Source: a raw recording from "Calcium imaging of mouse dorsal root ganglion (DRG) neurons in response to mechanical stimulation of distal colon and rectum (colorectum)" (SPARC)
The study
Colorectum, spinal nerves and T12 to S1 DRGs are removed together and kept alive in warm Krebs solution. The gut is distended, sheared by fluid flow or perfused with chemicals while a whole DRG is imaged, to characterise colorectal afferents and map them across ganglia.

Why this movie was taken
It is one of many recordings over animals, ganglia and stimuli, not chosen for its content. It shows the S1 DRG of a male mouse (14.5 weeks, saline group). VGLUT2 neurons express GCaMP6f (brighter when calcium rises); few of a ganglion's neurons serve the colon. The stimulus, inferred from the file name, is probably graded distension (15 to 60 mmHg); onset times are not recorded. "lyr3" may mean a focal layer (unsure). Top: widefield fluorescence, reduced in size. Bottom: same field, aligned, each spot's rise over baseline relative to its surroundings (black none, white 5%), lightly smoothed; it hides field-wide changes, and movement, focus shifts, debris or dust can light it up. 172 frames, 0 to 39.9 s, about 0.23 s apart; one in 14 of 2400 kept, so brief events may be missed. Scale unknown.

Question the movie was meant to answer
Do any neurons in this ganglion change their calcium signal during the recording, and if so which, when and for how long?

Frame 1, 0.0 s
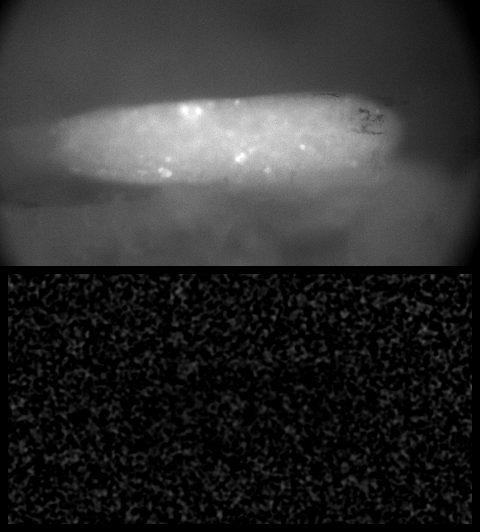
The S1 ganglion houses the cell bodies of sensory neurons, each with a single axon that splits into one branch to the periphery and one to the spinal cord. A few of these neurons should innervate the colorectum. From other work, stretch of the gut wall opens mechanosensitive channels in their endings, and the resulting spikes travel up the spinal nerve. Spikes that invade the soma open voltage-gated calcium channels; calcium then binds GCaMP6f, which brightens within tens to hundreds of milliseconds and fades more slowly as pumps and buffers clear the ion. The experiment, probably graded distension, asks which somata receive such spike trains and whether their firing lasts.

At the start the ganglion appears quiet. The rise-over-baseline map holds only fine, noise-like speckle across both tissue and background, with no soma-sized spot standing out. The whole ganglion glows diffusely, because widefield light collects signal from deeper, unfocused neurons, and a few somata, including a pair at one edge and small clusters along the other, are bright already. That resting brightness probably reflects strong reporter expression, superficial position or high resting calcium, perhaps in stressed cells; it does not show firing. The dark flecks near one end may be pigment cells in the capsule.

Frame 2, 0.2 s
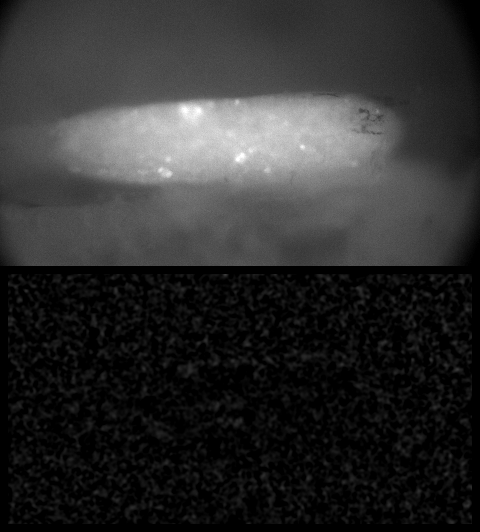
The ganglion's neurons still appear quiet: no soma rises clearly above the speckle in the rise-over-baseline map. Very faint patches now lie near the bright pair at one edge and the bright clusters toward the other. A fainter streak follows the ganglion's upper border, where there is only a tissue edge.

Bright somata and a border lighting weakly together, with no single cell filling in, fits a slight shift of the tissue better than calcium entry, because even a tiny displacement of a bright object mimics a small rise. A weak simultaneous rise in those somata cannot be excluded. GCaMP6f could respond to a spike burst within this 0.2 s, so a real response should soon grow into a compact, soma-shaped signal that outlasts neighbouring frames. Its absence gives no evidence yet of strong afferent firing, but single spikes could go undetected, and whether the gut is being distended yet is unknown.

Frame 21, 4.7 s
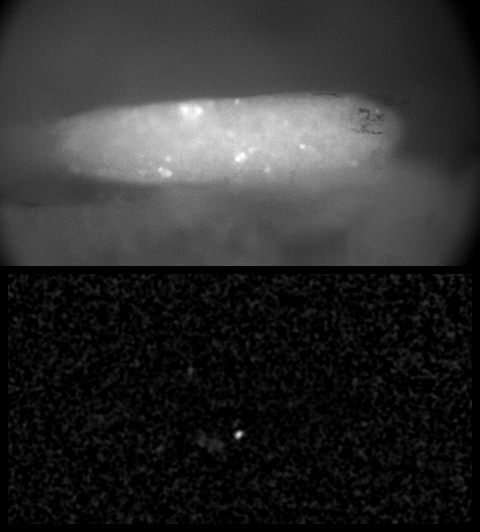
One neuron has probably just fired a burst. A compact, soma-like signal near the ganglion's lower margin, close to the central bright cluster, is no stronger than noise at 4.0 s, weak at 4.2 s and several times stronger by 4.7 s, when it nears the map's 5% limit. The rise over about half a second fits spikes opening calcium channels at the soma faster than pumps can clear the ion. Tissue movement explains it poorly, since the other bright somata and borders do not light up with it, though passing debris is not yet excluded.

The whole ganglion gives a very small jump at about 3.5 s, roughly half a second before this soma starts to brighten. The published version of this preparation distends the colorectum in 5 s pressure steps (PMC6513768), so the jump may be the gut tugging on its nerves as a step begins. The jump is barely above the jitter, so spontaneous firing remains possible.

A fainter, broader patch beside the soma, toward the same margin, appears at about the same time. It may be a deeper, defocused neuron sharing the input. Most of the ganglion stays quiet, as expected if few cells serve the colon, and the earlier faint patches never grew.

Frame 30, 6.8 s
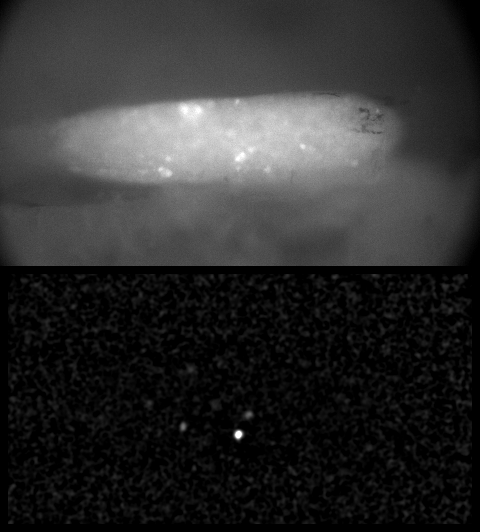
The first neuron has held high calcium for about two seconds, and a few others may now be joining it. Its signal reaches the map's ceiling by about 5 s and stays there in the same place, and the soma is now visible in the raw image just below the central bright cluster. Passing debris is therefore unlikely. The raw fluorescence, which has no such ceiling, holds about 9% above rest from 5.4 s and is still edging upward at 6.8 s. Calcium entry must therefore be keeping pace with clearance, so the cell is probably still spiking rather than slowly recovering from one large burst.

From about 6.3 to 6.5 s, two fainter compact signals emerge and strengthen by 6.8 s: one in the central cluster, one farther along the ganglion. Weaker spots are near noise. Their later onset could reflect higher-threshold afferents recruited as the gut wall is stretched further, though a small tissue shift could contribute, especially within the bright cluster.

The broad patch faded by about 5.8 s while its neighbour stayed high, which weakens the shared-input idea; a brief deep response or drifting material both fit.

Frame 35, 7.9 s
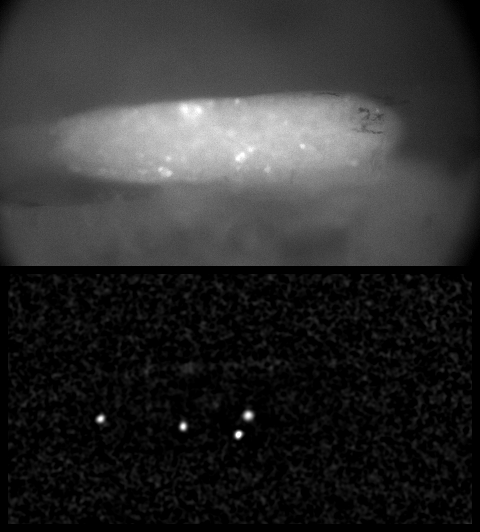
Several sensory neurons now appear to be firing together, as a fourth soma joins and the two late starters strengthen. The newcomer, toward the tapered end of the ganglion, is barely above noise at 6.8 s, clear at 7.0 s and near the map's ceiling by 7.9 s. The neuron in the central cluster and the middle neuron, between it and the newcomer, also climb steadily. In this kind of preparation GCaMP6f resolves single spikes up to about 4 per second (PMC6513768), so rises lasting about a second suggest that repeated spikes are adding calcium faster than it is cleared.

The first neuron is already going the other way. Its raw fluorescence peaks about 10% above rest at 7.5 s and falls to about 7% by 7.9 s, which the map's ceiling largely hides. Its firing is probably slowing while its fellows are still being recruited, as a fast-adapting ending would.

The staggered onsets, at about 4.2, 6.5 and 7.0 s, fit afferents of different thresholds or latencies. The ganglion drifts slowly over the same seconds, perhaps as the gut fills, and the upper border and bright pair glow weakly with it. The compact signals far exceed that glow, so movement explains the late starters poorly.

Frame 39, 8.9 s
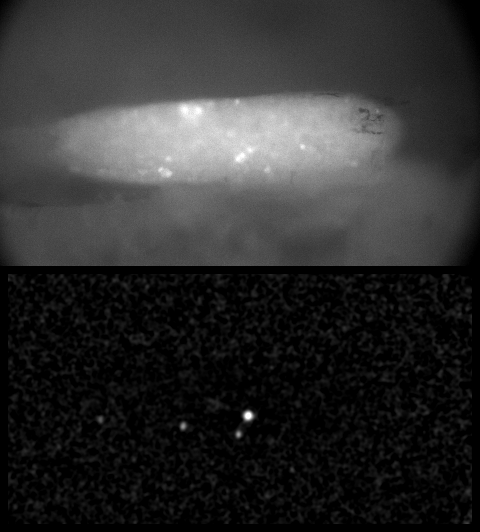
Three of the four active neurons are probably slowing or stopping their firing, while the one in the central cluster keeps its calcium high. The tapered-end neuron, last to start, falls from near the ceiling at 8.2 s to about a third of that at 8.9 s. The middle neuron halves over the same time, and the first neuron continues the decline it began at 7.5 s. With little new calcium entry, pumps and buffers could clear the ion at about this rate.

The ganglion jumps back between 8.4 and 8.9 s, about five seconds after its small jump at 3.5 s. That matches the 5 s pressure steps of the published protocol (PMC6513768), so the gut was probably just released from a distension step. Loss of wall tension would then explain why the tapered-end and middle neurons fall together. The first neuron began falling a second earlier, so its decline looks more like adaptation under held pressure.

The cluster neuron rises from about 6% above rest at 7.9 s to about 7% at 8.9 s, so a field-wide focus shift fits poorly. If it is an afferent of the same stimulus, its firing outlasts the release; it may instead be firing on its own.

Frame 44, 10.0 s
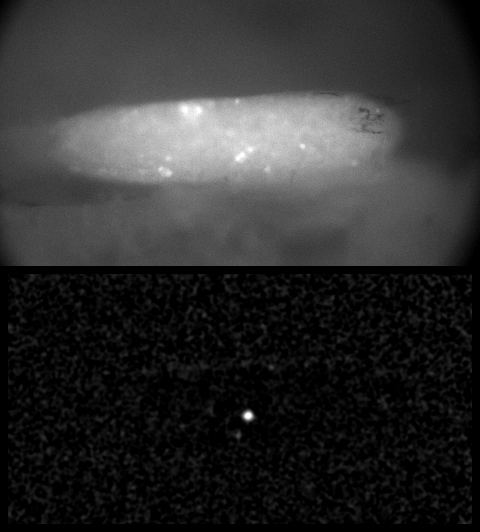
Only the neuron in the central cluster still holds high calcium; the other three are at or close to baseline. The tapered-end neuron merges with noise by about 9.3 s and the middle neuron by 9.6 s, so their responses lasted roughly two and three seconds. The first neuron keeps only a faint signal at 10.0 s, after more than five seconds of raised calcium.

Once they start falling, the tapered-end and middle neurons lose calcium with time constants of about half a second, and the first neuron of about one second. The cluster neuron's raw fluorescence is unchanged, about 7% above rest at both 8.9 and 10.0 s. Calcium entry is therefore probably still balancing clearance, which means continued spiking more than a second after the gut seems to have been released. Ongoing firing of its own, or a long afterdischarge, would fit better than a slowly adapting response to held pressure.

At 10.0 s the ganglion jumps again, as far and as sharply as it jumped back at 8.6 s, and the upper border glows faintly with it. This is probably the gut being distended again, after a pause of about 1.5 s; no soma has clearly answered yet.

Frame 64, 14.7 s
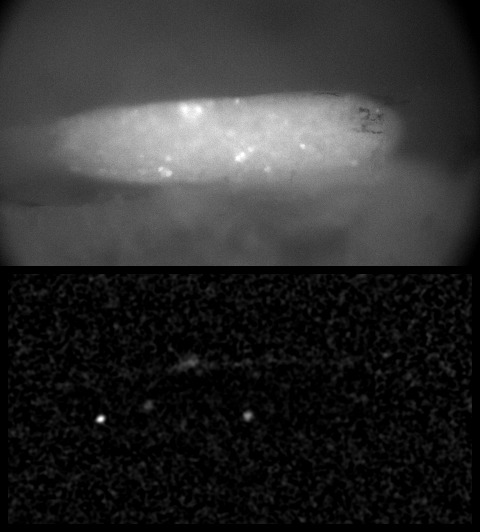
Several sensory neurons have probably answered a second distension step, each in its own way. Within about half a second of the ganglion's jump at 10.0 s, the tapered-end neuron and the first neuron brighten together, joined by a soma between the tapered end and the cluster, which I will call the inner neighbour. Onsets this close together, straight after a mechanical event, suggest a shared stimulus rather than independent firing. The ganglion stays displaced throughout, as if pressure were held.

Under that hold the cells differ. The first neuron peaks at 10.5 s and is gone by about 11.7 s, where its earlier response lasted over five seconds; its ending may have desensitised and now signals mainly the onset. The inner neighbour peaks near 11.2 s and fades slowly, as an adapting ending would. The tapered-end neuron fires briefly, is lost in noise at 12.1 s, then climbs again to near the ceiling by 14.7 s. The middle neuron gives one weaker bout from 11.9 s, peaking at 12.4 s.

The cluster neuron declines only slightly until about 13.1 s, then drops to about half its peak by 14.7 s with the ganglion still displaced, so its firing probably slowed without any release. The bright pair and border glow most at 14.7 s, when the displacement is near its largest, which fits movement.

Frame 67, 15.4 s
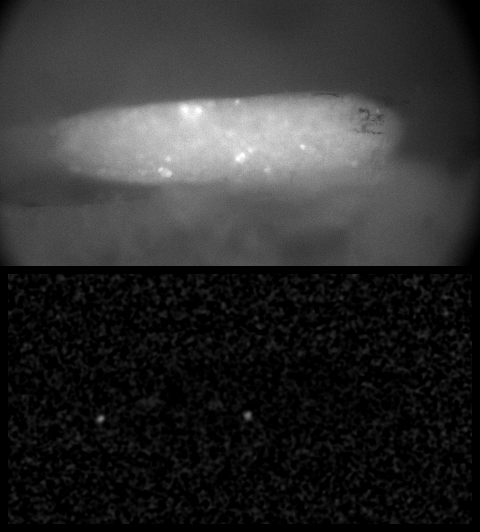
The neuron near the tapered end has probably stopped or sharply slowed its second bout of firing, because the gut has just been released. Its signal is near the map's ceiling until 14.9 s, then falls by half by 15.4 s, with a time constant of about half a second. That fits GCaMP6f following calcium clearance with little new entry through the soma's channels. The inner neighbour fades at the same moment and is nearly lost in noise by 15.4 s.

The ganglion jumps back between 14.9 and 15.4 s, about five seconds after it jumped out at 10.0 s. The published version of this preparation holds each pressure for 5 s (PMC6513768), so this was probably the end of a step. The glow over the bright pair and border vanishes with the jump, while the compact signals remain, which supports movement as the cause of that glow.

The cluster neuron behaves differently and keeps a modest, slowly declining signal. It may be sustained by sparse spikes, or may clear the remainder of its calcium load more slowly than the others. No new neuron clearly joins.

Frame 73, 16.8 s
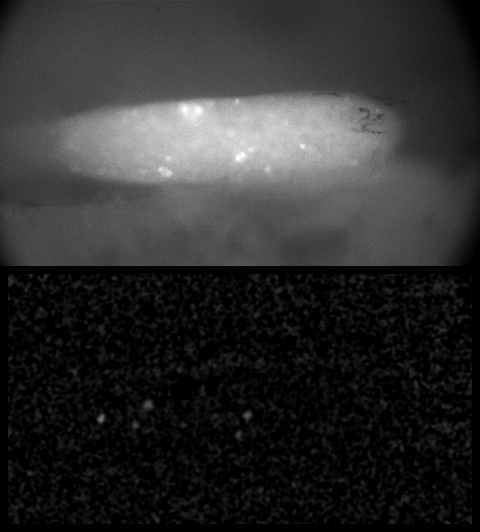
Several sensory neurons have probably just been recruited together by a third distension step, after a brief lull. The tapered-end neuron finishes clearing calcium by about 16.1 s, and the cluster neuron fades slowly. The ganglion then jumps sharply at 16.6 s, and by 16.8 s the tapered-end neuron and the inner neighbour brighten, the first neuron flares weakly, and the cluster neuron begins to recover slightly. A soma that was silent until now, lying between the tapered-end neuron and the inner neighbour, also lights up; I will call it the near neighbour.

The jump comes 6.6 s after the one at 10.0 s, and that one came 6.5 s after the first. Such regularity points to the computer-controlled pressure steps of this preparation (PMC6513768) rather than gut contractions. Contractions are also less likely if the bath contains nifedipine, as in that study. Movement may add to the faint border glow, but the resting-bright pair does not light up, so it explains the compact signals poorly.

A faint patch near the lower margin, just beyond the first neuron, shows from 15.6 to about 16.1 s. It lies apart from the broad patch seen near 4.7 s, and its source is unclear.

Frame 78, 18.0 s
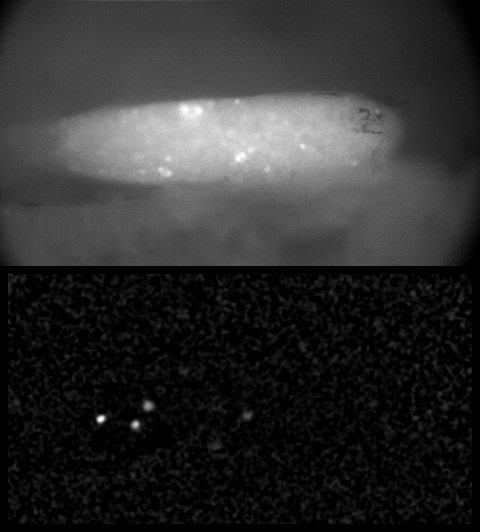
Three neurons toward the tapered end are probably still firing under held distension, so the joint onset has grown into sustained activity with a different time course in each cell. The tapered-end neuron climbs close to the map's ceiling by 17.5 s and stays there, while the inner neighbour rises by 17.0 s and then holds a moderate plateau, as if calcium entry and clearance were balanced. The near neighbour stays low until 17.5 s, then brightens strongly by 18.0 s, which suggests a few early spikes followed by a stronger burst.

The near neighbour showed nothing during the first two steps. If pressure rises from step to step, it behaves like a high-threshold stretch afferent, of the kind that responds only to stronger, noxious distension (PMC6513768).

The cluster neuron rises slightly, then slowly dims. The first neuron's flare is lost by about 17.7 s, so it answered little more than the onset. The broad patch near the lower margin, in the same place as at 4.7 s, returns faintly from about 17.3 s. The border glow fades while the three compact signals hold or grow, which argues against movement as their cause.

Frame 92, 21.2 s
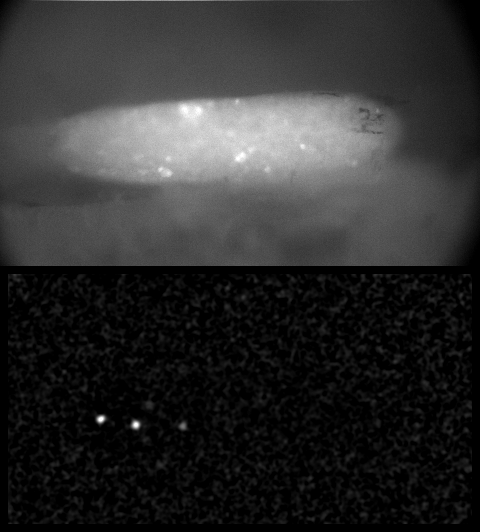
Two neurons toward the tapered end are probably in sustained firing, while their companion winds down. The tapered-end neuron stays at or near the map's ceiling throughout, almost four seconds so far, and the near neighbour climbs to the ceiling by about 19.1 s and holds there; both somata are now faintly visible in the raw image. In raw fluorescence both sit about 6 to 9% above rest with no steady fall until about 20.5 s. Since the tapered-end neuron can lose most of its signal within a second, continued calcium entry explains this plateau better than slow clearance. These two cells signal held stretch well, as slowly adapting afferents do.

The inner neighbour leaves its plateau after 18.4 s, recovers slightly around 19.8 s and is weak by 21.2 s, perhaps with dwindling, sparse spikes. The cluster neuron reaches baseline only at about 20.3 s. The broad lower-margin patch fades by about 19 s.

At 20.8 s another soma emerges between the active pair and the cluster and strengthens by 21.2 s. It sits where the middle neuron responded earlier, so this is probably the same cell, joining about four seconds into the step. Without border glow, these opposing changes suggest separate firing patterns rather than tissue movement.

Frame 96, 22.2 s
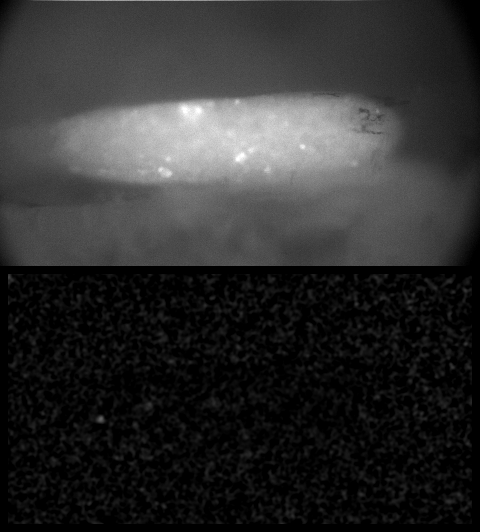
The neurons near the tapered end have probably stopped or sharply slowed their firing almost together, because the third distension step has ended. The ganglion jumps back between 21.5 and 21.9 s, about five seconds after it jumped out at 16.6 s. The tapered-end neuron and the near neighbour are still near the map's ceiling at 21.5 s and dim from 21.7 s; by 22.2 s the neighbour is almost lost in noise and the tapered-end neuron keeps a modest signal. The middle neuron fades with them after little more than a second. Time constants of roughly half a second fit clearance of calcium by pumps and buffers once entry slows, and they support continued spiking during the plateau.

Onsets were staggered but offsets nearly coincide, as expected when afferents with different thresholds and latencies all lose wall tension at once. A focus change is unlikely, since the resting-bright somata stay sharp. The inner neighbour strengthens slightly until about 21.7 s before fading more slowly, so the offset is not uniform.

A very faint patch near the lower margin at about 21.9 s lies just beyond the first neuron, not where the broad patch was, and its source is unclear.

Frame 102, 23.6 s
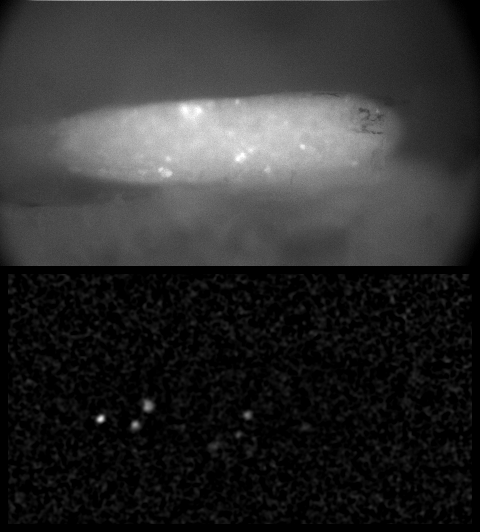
Several sensory neurons have probably begun firing together again, as a fourth distension step starts after a short silence. Calcium in the tapered-end neuron falls into the noise by about 22.6 to 22.9 s and no soma stands out at 22.9 s, so spiking had probably stopped. The ganglion jerks at 23.1 s, and in the same frame the tapered-end neuron and the inner neighbour reappear faintly. The near neighbour and the first neuron join by 23.3 s, and the cluster neuron by 23.6 s, when the tapered-end neuron is already strong.

This jerk comes 6.5 s after the last one, matching the earlier spacing of 6.5 and 6.6 s. Movement and recruitment now recur together on a regular schedule of about 5 s on and 1.5 s off, which fits a programmed stimulus much better than rhythmic gut contractions. The displacement lasts only one sampled frame this time, while the calcium signals grow, so movement does not explain them.

The first neuron again flares only at the onset. The broad lower-margin patch returns weakly with the others, in the same place as before, which revives the idea of a deep neuron sharing the input.

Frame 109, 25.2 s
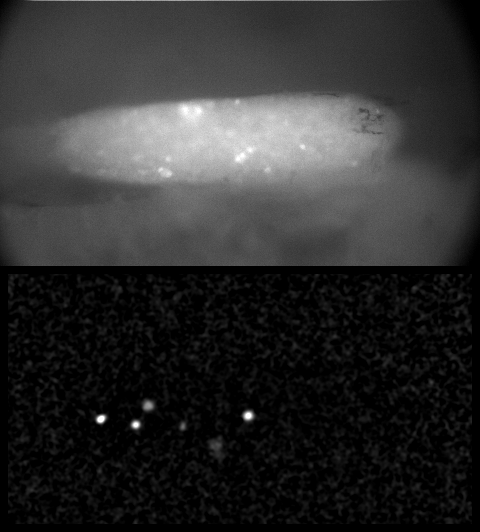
The jointly recruited neurons are probably now in sustained firing under the fourth distension step, each with its own response profile. The tapered-end neuron nears the map's ceiling by about 23.8 s and stays there, while the near neighbour reaches it by about 24.3 s. The inner neighbour peaks near 24.3 s, then dims slightly. This repeats the pattern of the third step, as expected if each afferent reads the same stimulus with its own threshold and adaptation.

More of the group takes part than before. The cluster neuron barely responded to the third step, but now jumps to the ceiling by 24.0 s and is distinct in the raw image. The middle neuron joins at 24.5 s, about 1.4 s into the step, where it took about four seconds last time. If pressures ascend, as in the published protocol (15, 30, 45 and 60 mmHg; PMC6513768), the strongest stretch is now acting, and stronger drive would explain both changes. The first neuron is silent again by about 24.0 s.

The broad lower-margin patch strengthens and persists alongside them, at its clearest so far, favouring a deep, defocused neuron over drifting debris, though tissue movement remains possible.

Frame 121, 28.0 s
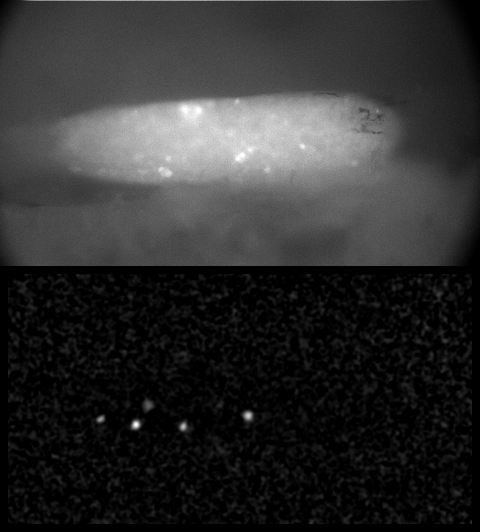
The jointly recruited neurons are probably adapting at different rates while the distension is held. The tapered-end neuron leaves the map's ceiling after about 26 s and declines steadily to less than half by 28.0 s. This same soma halves within about half a second after a release, so the slow decline suggests spikes becoming sparser, with continued calcium entry partly offsetting clearance. The near neighbour stays at or near the ceiling and shows little adaptation, the inner neighbour dims gradually, and the cluster neuron begins to weaken only after about 27 s.

The middle neuron goes the other way: it strengthens, dips at 27.1 s, then recovers to its strongest of this step by 27.8 s, perhaps through a second burst. A rise alongside these declines argues against a field-wide focus change.

The broad lower-margin patch peaks at about 25.7 s and fades over the next two seconds, reaching noise by about 28.0 s. If it is a deep neuron sharing the stimulus, it adapts about as fast as the tapered-end neuron. A weak spot between the middle and cluster neurons peaks near 27.3 s, too faint to call a response.

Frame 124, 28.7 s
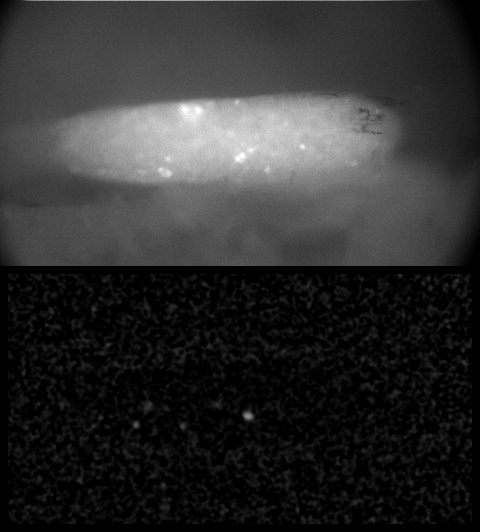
The fourth distension step has probably ended, because calcium now falls in all the active neurons at once. The ganglion twitches at 28.0 s, 4.9 s after the jerk that opened this bout, again close to the 5 s steps of the published protocol (PMC6513768). The near neighbour, still close to the map's ceiling at 28.0 s, drops to a weak signal by 28.7 s, and the middle neuron falls by two thirds over the same time. The tapered-end neuron, already declining, reaches noise by about 28.7 s, and the inner neighbour fades more slowly. Falls this quick suggest that spiking has stopped and pumps and buffers are clearing the calcium.

This is the fourth release in a row at which several cells dim together, which ties their firing to the stretch itself. Rhythmic contraction of the gut is not needed to explain it.

The cluster neuron dims far less, as it also outlasted the others in the first bouts. Lingering spikes, or slower clearance in that cell, would both fit. A very faint spot between it and the middle neuron persists from 28.2 s, too weak to call a response.

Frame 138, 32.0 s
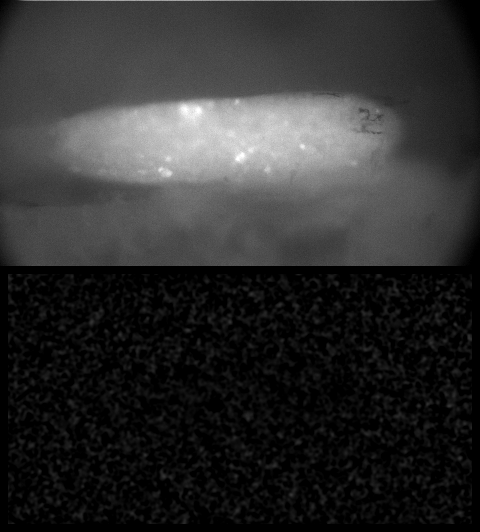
The ganglion is returning to rest after the distension, as the cluster neuron slowly clears its last calcium. The other responders are at or near noise by about 29.4 s, so their spiking has probably stopped. The cluster neuron instead dims over about four seconds, becoming faint by 31.5 s and barely distinguishable at 32.0 s.

Its decline has a time constant of nearly four seconds here and about two and a half seconds after its first long response, against roughly half a second for the tapered-end, near-neighbour and middle neurons. A repeatable difference this large suggests slower calcium clearance, a larger load or an afterdischarge as that cell's own property. A slight recovery near 29.9 s hints at a few late spikes, which would also stretch the tail.

The earlier jumps of the ganglion came about every 6.5 s, so a fifth step would have started near 29.6 s. The ganglion does not jump and no new soma rises by 32.0 s. The published protocol has four pressures (PMC6513768) and four steps can be counted here, so the stimulus series has probably finished.

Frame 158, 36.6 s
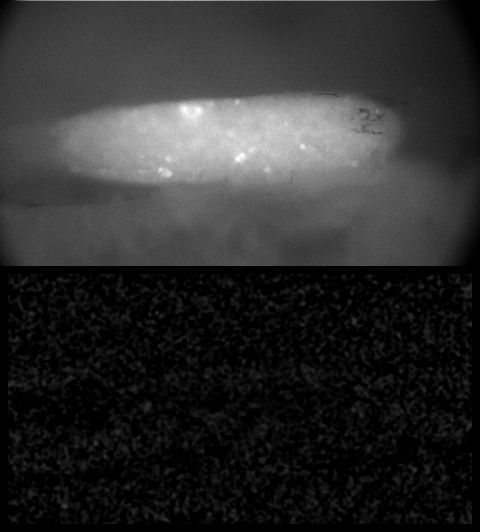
The ganglion's neurons have fallen quiet, with no soma holding a clear signal from about 33 s until the last half second. The cluster neuron has finished clearing its calcium, so pumps and buffers have probably brought every earlier responder back near baseline. The resting-bright somata stay in view, so loss of focus does not explain the silence.

This is the longest pause since the first response, and the ganglion makes none of the sharp, regular jumps that accompanied each earlier bout. Steps every 6.5 s or so would have been due near 29.6 and 36.2 s. Silence with no sign of a new stimulus fits a finished distension series, so fatigue of the endings need not be invoked.

At about 36.2 s the whole field, including the bath and tissue around the ganglion, dims by about 2%. That points to the lamp rather than to the neurons. The inner neighbour begins to brighten weakly at 36.4 to 36.6 s while its surroundings dim, so it may be starting a small response. A slight movement at the same time makes this uncertain.

